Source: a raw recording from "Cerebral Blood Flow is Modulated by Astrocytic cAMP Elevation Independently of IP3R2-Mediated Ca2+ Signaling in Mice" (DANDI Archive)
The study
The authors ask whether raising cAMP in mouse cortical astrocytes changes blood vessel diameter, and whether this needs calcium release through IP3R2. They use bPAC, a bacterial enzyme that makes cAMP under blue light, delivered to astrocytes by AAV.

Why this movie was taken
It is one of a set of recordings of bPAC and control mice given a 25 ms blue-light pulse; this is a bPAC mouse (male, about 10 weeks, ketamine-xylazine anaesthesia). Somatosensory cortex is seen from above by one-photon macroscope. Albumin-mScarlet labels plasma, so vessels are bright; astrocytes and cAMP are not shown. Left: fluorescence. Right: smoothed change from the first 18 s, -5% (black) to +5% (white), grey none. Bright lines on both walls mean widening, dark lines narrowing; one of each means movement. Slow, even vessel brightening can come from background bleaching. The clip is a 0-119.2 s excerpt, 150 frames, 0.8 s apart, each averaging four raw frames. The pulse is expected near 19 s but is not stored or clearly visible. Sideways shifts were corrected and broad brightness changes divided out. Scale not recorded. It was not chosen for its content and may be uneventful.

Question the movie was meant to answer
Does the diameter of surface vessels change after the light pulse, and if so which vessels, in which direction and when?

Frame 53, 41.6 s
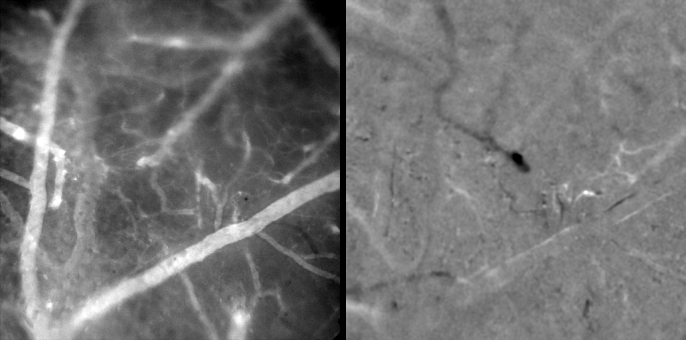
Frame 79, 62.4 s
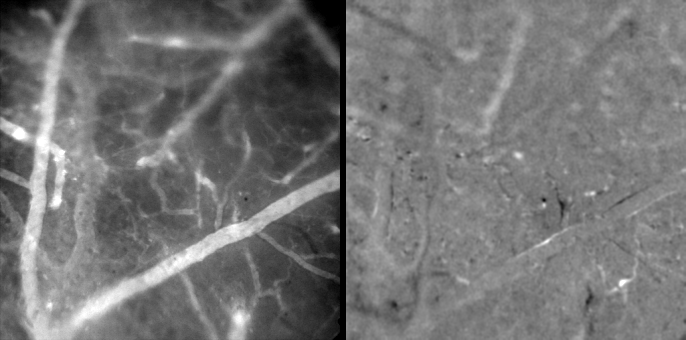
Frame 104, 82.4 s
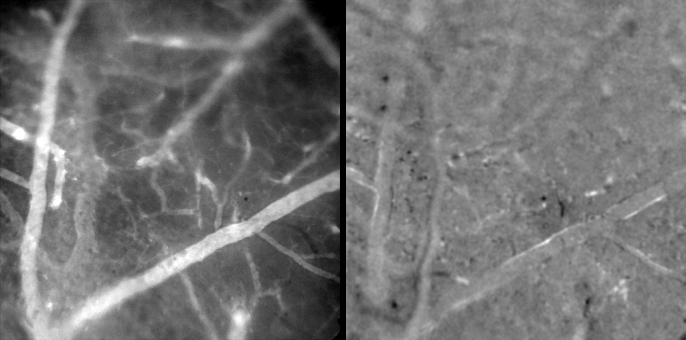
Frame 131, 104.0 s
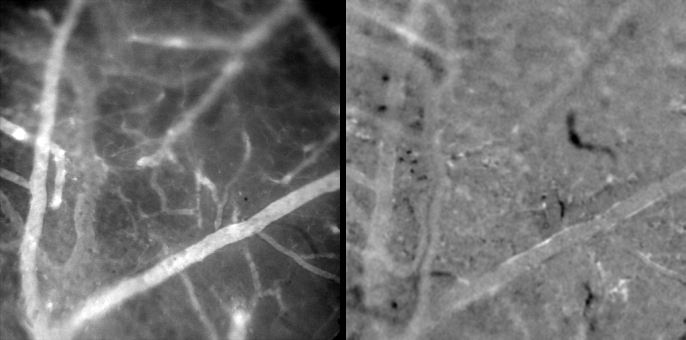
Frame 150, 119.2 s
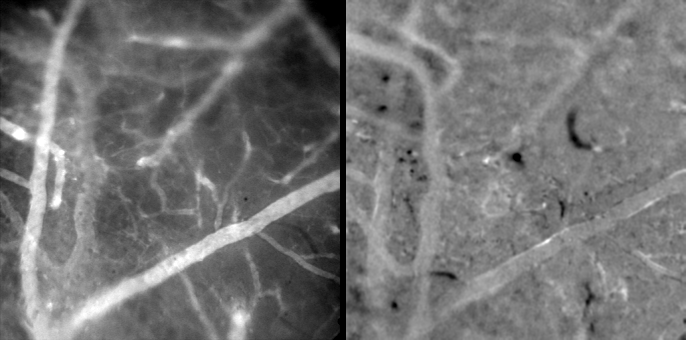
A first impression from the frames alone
One microvessel holds fixed contents twice, first plasma-rich and later red-cell-rich. Seen in the kymograph: from 0 to about 4.8 s two parts of this line are steadily bright, the signal then switches off and a dark segment crosses at about 7-9 s. At about 83-87 s a bright segment crosses in the same direction, followed by a dark column that is fixed until nearly the end. The later dark parts lie at about the same places as the early bright parts. Inference: this vessel is probably prone to stopping, perhaps at a narrow outlet or plug, and its signal depends on which blood is trapped. The early episode precedes the expected pulse, so cAMP is not needed.

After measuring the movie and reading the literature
One tiny brain vessel repeatedly stops and restarts
In one anaesthetised mouse, one microvessel in the cortex appears to stop for about 70 and then 29 seconds between three short bursts of movement, and its contents creep slowly through the thin upstream part before two of the bursts, most likely because blood cells briefly plug it.

One curved microvessel was said to freeze twice, first bright, later dark. This is one vessel in one mouse. What cannot be tested here comes first: what plugs it, and whether its wide limb is truly still, need labelled cells or line scans.

I traced the vessel from a small spot, through a thin loop, into the wide limb. The unrolled kymograph shows that both episodes belong to one path. Contents move in three bursts, starting at 4.8, 83.2 and 117.6 s. Their peak changes are 4.9, 7.2 and 5.4 times the median, above all 114 random copies of the path in this movie (at most 4.45). In the second burst a bright front leads and a dark column follows, arriving at the far end by 88.0 s. The third is displacing that column as the clip ends.

Between bursts, the upstream part nearly stands still. A dark band waits from 26 to 58 s and then creeps with increasing speed until the 83.2 s burst; in the next interval a bright band creeps until about 117.6 s. The left panel, referenced to frames with moving contents, shows the same.

Several results go against a simple frozen tube. The limb's fixed texture in the middle interval is largely baseline imprint. Its quietness is shared by many other small vessels, and its slow profile change is no different from control paths. It does not creep consistently with the upstream part, and five small upstream steps barely reach it. A side branch feeding the limb with steady blood remains possible.

Could the processing have produced this? Averaging four raw frames hides fast flow and can make it look still, but cannot make bands creep. One-photon projection can overlay vessels, and one crossing capillary does switch independently. The excerpt cuts the first interval and the last burst. Drift, focus and clipping do not explain it.

The best-supported biology is recurrent capillary stalling, with a cell-like plug as one candidate cause beside low driving pressure and contractile closure; cause is untested. The first burst and the stop near 12.8 s precede the expected pulse, so light is not required. No other movie of five shows the full pattern by the same weak test.

The record does not mention stalls; the paper was not found. The nearest paper opened, PMC10495839, already reports that some capillaries stall repeatedly, and others report stalls lasting minutes. What is left is a clear example, with slow creep before two of three bursts that I did not find in the passages read.

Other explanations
About what happens:
1. Limb carries steady uniform blood from a side branch, and only its hematocrit changes (about 20% for the limb). For: quietness is not proof; upstream-only steps; no consistent limb creep. Against: bursts run through both parts in sequence.
2. Artefact of drift, focus, clipping or normalisation (under 3%). Against: left panel, independent reference, drift at most 0.04 px.
3. Overlapping separate vessels (about 5%). For: one-photon depth projection; another capillary crosses near s=50-58 and switches by itself at 28.8-46.4 s. Against: continuous fronts in 3 of 3 bursts.
About why it stops, if it stops:
4. Low driving pressure or flow competition between neighbours (about 30%, alone or with a plug). For: neighbouring capillaries also switch; upstream steps.
5. Contractile closure by pericytes or muscle (about 15%). Diameter not resolved; untested.
6. Light or cAMP (about 3%). Burst 1 (4.8 s) and the stop near 12.8 s precede the expected pulse at 19 s, whose time is not stored.

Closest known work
Nearest: PMC10495839 (opened). Bessel two-photon imaging; stalls are stationary red-cell shadows; most last <8 s; a subset of capillaries stalls repeatedly. Same: recurrent stops in one vessel. Left as new: only that in this single vessel contents can be followed through three bursts, with slow accelerating creep in one interval.
PMC12340613 (opened): stalls lower oxygen, can last minutes and recur in the same capillaries.
PMC13334891 (opened): review; up to 3% of healthy capillaries stalled at a time; previously stalled ones more prone; leukocyte, red-cell or platelet plugs.
PMC8962364 (opened): leukocyte-linked stalling after pericyte loss, OCT angiography.
PMC8754422 (opened): review of neutrophil-caused stalling. 
No creep was described in the passages read of these; they were not read in full.
PMC11249390 (abstract only): stalling and transit time in inflammation.

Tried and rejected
Right-panel texture as proof of mid-interval stasis: rejected, baseline imprint. Low frame-to-frame change as proof: rejected, many small vessels are as quiet. Limb profile change within the interval: uninformative, control paths change as much. Rigid shift of limb contents: inconsistent. Spot at s=0-6 as a flow indicator: rejected, it steps without a burst. Step-pixel counts across movies: not used, they include wall motion. A red-cell train directly behind the plug: not seen; the region behind becomes bright. Micrometres: scale not recorded.

